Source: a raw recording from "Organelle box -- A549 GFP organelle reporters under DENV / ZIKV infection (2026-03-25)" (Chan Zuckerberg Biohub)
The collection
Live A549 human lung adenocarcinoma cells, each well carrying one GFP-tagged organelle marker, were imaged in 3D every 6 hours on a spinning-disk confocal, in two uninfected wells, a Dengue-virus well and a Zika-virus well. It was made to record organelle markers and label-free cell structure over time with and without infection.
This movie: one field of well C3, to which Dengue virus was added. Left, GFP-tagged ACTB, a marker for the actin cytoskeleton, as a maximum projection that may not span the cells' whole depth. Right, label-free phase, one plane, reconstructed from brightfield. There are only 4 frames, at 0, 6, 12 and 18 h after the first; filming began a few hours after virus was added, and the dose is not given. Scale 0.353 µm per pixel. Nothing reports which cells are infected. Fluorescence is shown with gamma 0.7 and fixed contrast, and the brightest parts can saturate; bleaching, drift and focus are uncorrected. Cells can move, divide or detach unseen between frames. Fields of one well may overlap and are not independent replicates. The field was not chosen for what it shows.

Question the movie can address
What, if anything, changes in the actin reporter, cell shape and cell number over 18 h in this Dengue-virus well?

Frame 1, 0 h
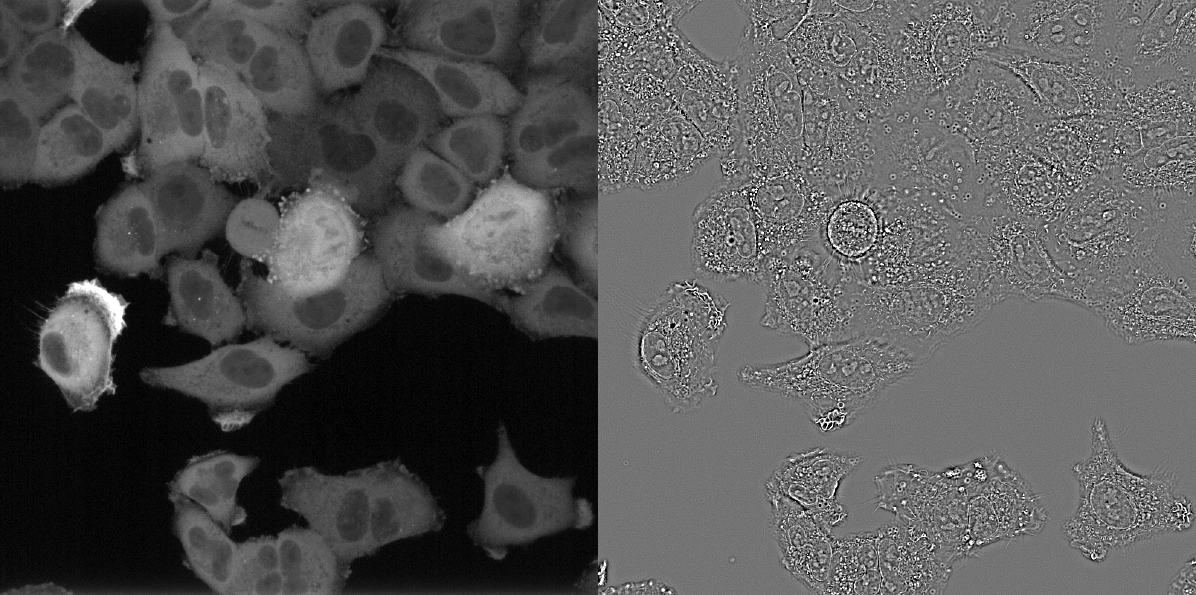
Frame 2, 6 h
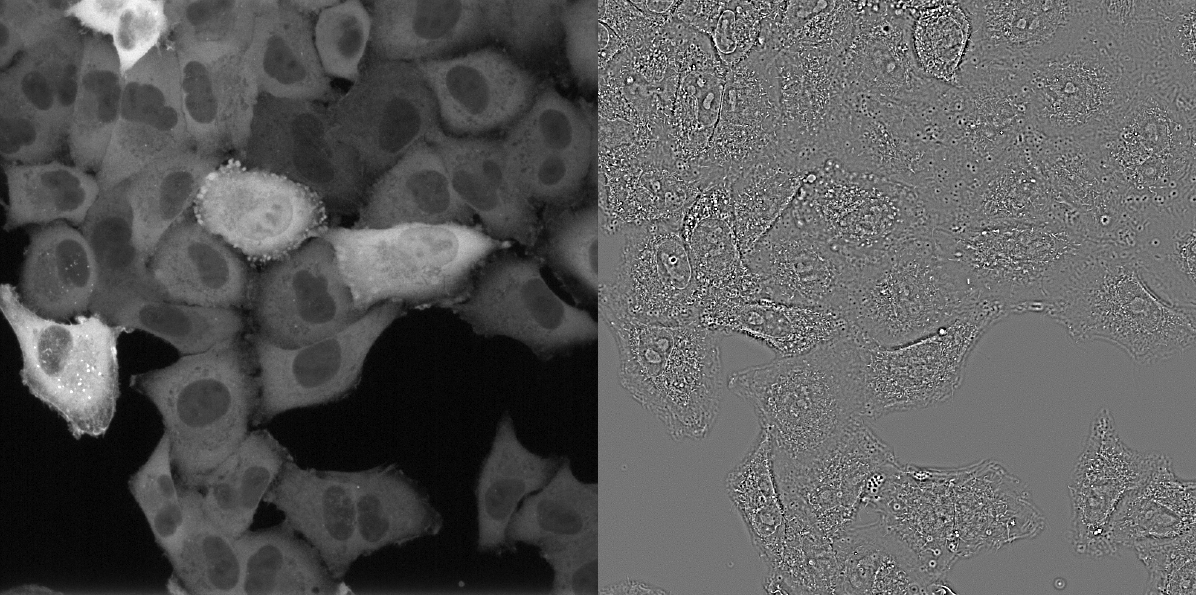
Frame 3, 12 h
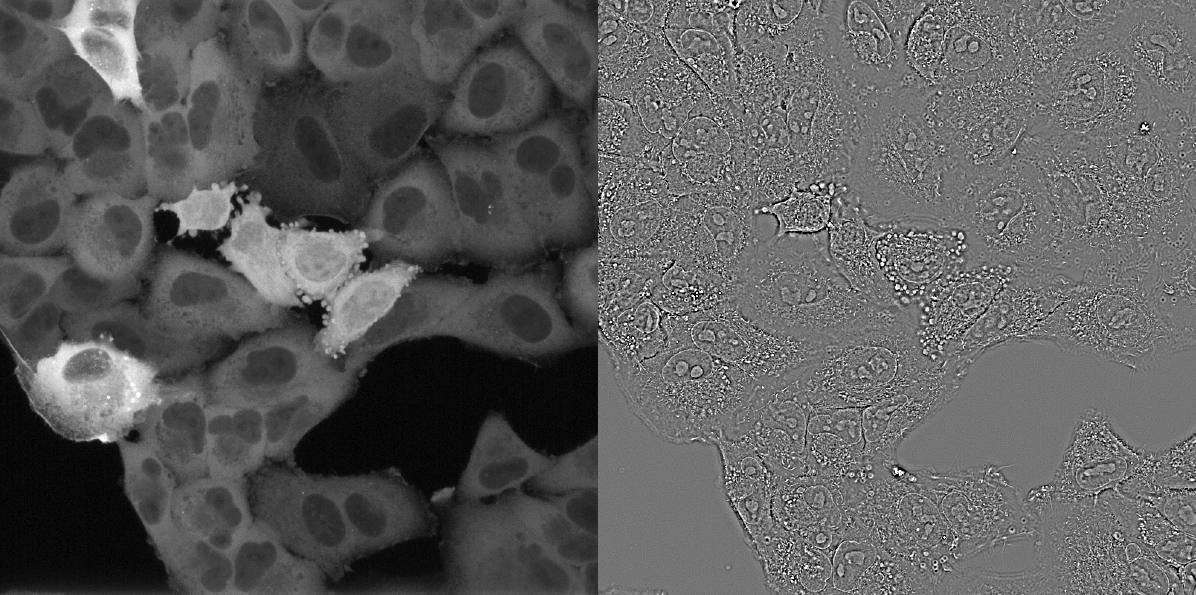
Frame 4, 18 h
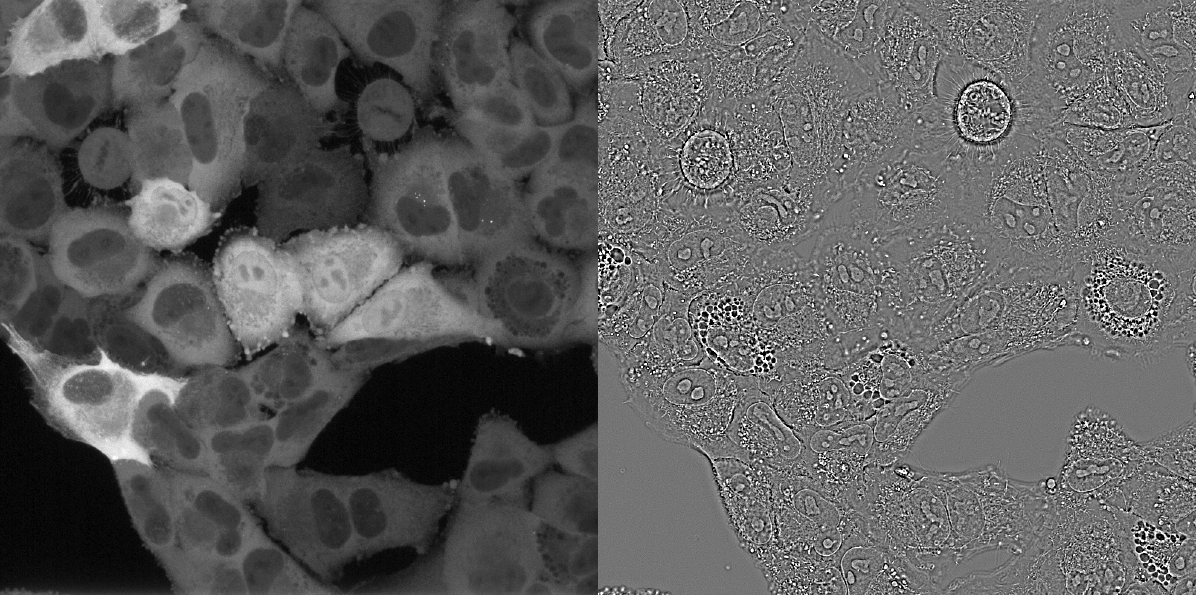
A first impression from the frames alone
Cytoplasmic vacuolation appears in scattered cells within one 6 h interval. Frames: at 18 h these cells hold many rounded vacuoles that are clear in phase, with matching dark holes in GFP-ACTB where visible. No comparable cells are evident at 12 h. Neighbours look ordinary and the cells stay attached. Per the notes, two uninfected fields lack such cells at this time, other fields of this Dengue well have one or none, and a Zika field has several with larger vacuoles. Known: flaviviruses remodel ER membranes, and Zika can cause ER-derived vacuolation. Inference: this could be a late step in the most advanced infected cells, but macropinosome, endosome or stress vacuoles fit as well. One frame and no infection marker leave the cause open.

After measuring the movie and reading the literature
Bubble-filled cells appear in a Dengue-exposed well
In one field of a Dengue-exposed well, five of about 45 attached lung cells were full of bubble-like compartments at 18 hours that were not evident at 12 hours, but nothing shows that these cells were infected or that the virus was the cause.

What this movie cannot test comes first: no signal marks infected cells or organelles, there is one Dengue well, and scoring here was by eye and unblinded. The cause is therefore open.

What is seen is solid but narrow. At 18 h, five of about 45 attached cells have cytoplasm packed with round compartments, dark with bright rims in phase. In three of the five, GFP-actin is depleted at the same positions after allowing for five tests; in the other two the support is weak or absent. Dark cores measure about 1.4-1.8 µm, the largest about 2.5 µm. In one cell they ring the nucleus.

Onset looks abrupt. Large round dark objects number 2, 1, 2 and 20 at 0, 6, 12 and 18 h. Phase is a single plane and focus varies, so phase alone would not settle this. Two cells, B and C, have both supported GFP holes at 18 h and likely predecessors without comparable holes at 12 h. One predecessor is faintly mottled, one vacuolated cell has dim patches nearby at 12 h, and one is cut by the field edge. A projection can hide small vacuoles, so smaller early ones may have been missed; it is unlikely to invent holes that match phase.

The link to virus is weak. Other fields of the well have one cell (in a GFP gap, phase only) and none. One Zika field has about three cells with fewer, larger, irregular vacuoles. Two uninfected fields have none by eye at 18 h, but so does one Dengue field, so absence in two controls says little. An uninfected cell edge carries dark dots with some GFP holes at 6 h, though of different appearance. Automated counts do not help across movies: they miss the cells seen by eye in DENV_8 and ZIKV_5 and score mitotic cells.

Best reading: real swelling of membrane compartments, type unknown. I give Dengue exposure about 45% as the cause and sporadic, virus-independent vacuolation the same; focus artefact and lipid droplets share the rest.

No paper accompanies the record. The nearest opened work is a review of ER-derived vacuoles and paraptosis-like death in Zika-infected cells (PMC6971992), with a myoblast study (PMC7508361). Dengue raises vacuolated blood phagocytes over a high mock rate (PMC8121593). The primary Zika paper was not read. If the virus is the cause, what is new is Dengue in A549 cells and onset within 6 h. The decisive test is blind scoring across all wells with dsRNA or NS3 and ER, lysosome and fluid-uptake markers.

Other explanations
1. Virus-independent sporadic vacuolation (macropinosomes, swollen endosomes/lysosomes, medium or imaging stress): about 45%. For: low, uneven numbers, no marker, few controls; a bead-like cluster of dark dots with some GFP holes sits at a cell edge in uninfected1_4 at 6 h. Against: that cluster looks different (edge, very uniform dots), and no comparable cell is seen in 2 uninfected fields at 18 h.
2. Focus or reconstruction artefact (already vacuolated at 12 h but out of plane): about 5%. Phase is one plane and focus varies. Against: GFP projections show holes at 18 h and not at 12 h in B and C. But the projection may not span the cell, and can hide small vacuoles beneath bright cytoplasm, so small early vacuoles are not excluded.
3. Lipid droplets: about 5%. Expected high index and bright, as nucleoli are; these are dark. Focus-dependent polarity is a caveat.
4. Dying cells: not seen by 18 h; later fate not filmed. This is an outcome and not an exclusive cause.

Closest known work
Nearest opened: PMC6971992 (passages), a review reporting extensive ER-derived vacuoles and paraptosis-like death in Zika-infected cells by time-lapse and electron microscopy, citing Monel et al. 2017. Same: vacuolation after flavivirus exposure. Differs: Zika, infection known, compartment identified.
PMC7508361 (opened, passages): Zika-infected human myoblasts, strong vacuolation at 48 h. Differs in virus, cell, time.
PMC8121593 (opened, passages): Dengue exposure of whole blood, 82.5% vacuolated mononuclear cells at 24 h vs 24.1% mock, linked to TNF-alpha. Same virus. Differs: blood phagocytes, fixed and stained; mock is also high.
PMC5829438 (opened, passages): Dengue cytopathic effect in retinal epithelium by 48 h; no passage for 'vacuol'.
Not opened: Monel 2017 (PMC5470047, id seen; a check tried another, wrong id); PMC9267113 (drug-induced A549 vacuolation, methuosis) and PMC6249643 (label-free viral cytopathic effect), abstracts only.
Left as new, if virus-caused: Dengue-exposed A549 cells and onset within one 6 h interval.

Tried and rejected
Strict blob detector: failed its positive control, discarded. Cluster counts as a cross-movie test: rejected, since they miss cells seen by eye and score mitotic or rounded cells, including in controls. GFP holes as a general criterion: not usable in DENV_8, where the vacuolated cell shows no GFP; lysis of that cell is not excluded, but neighbouring phase-visible cells also lack GFP at earlier times, so an unlabelled or very dim cell is simpler. Not opened: DENV_7, ZIKV_4, uninfected1_2, uninfected2_8.

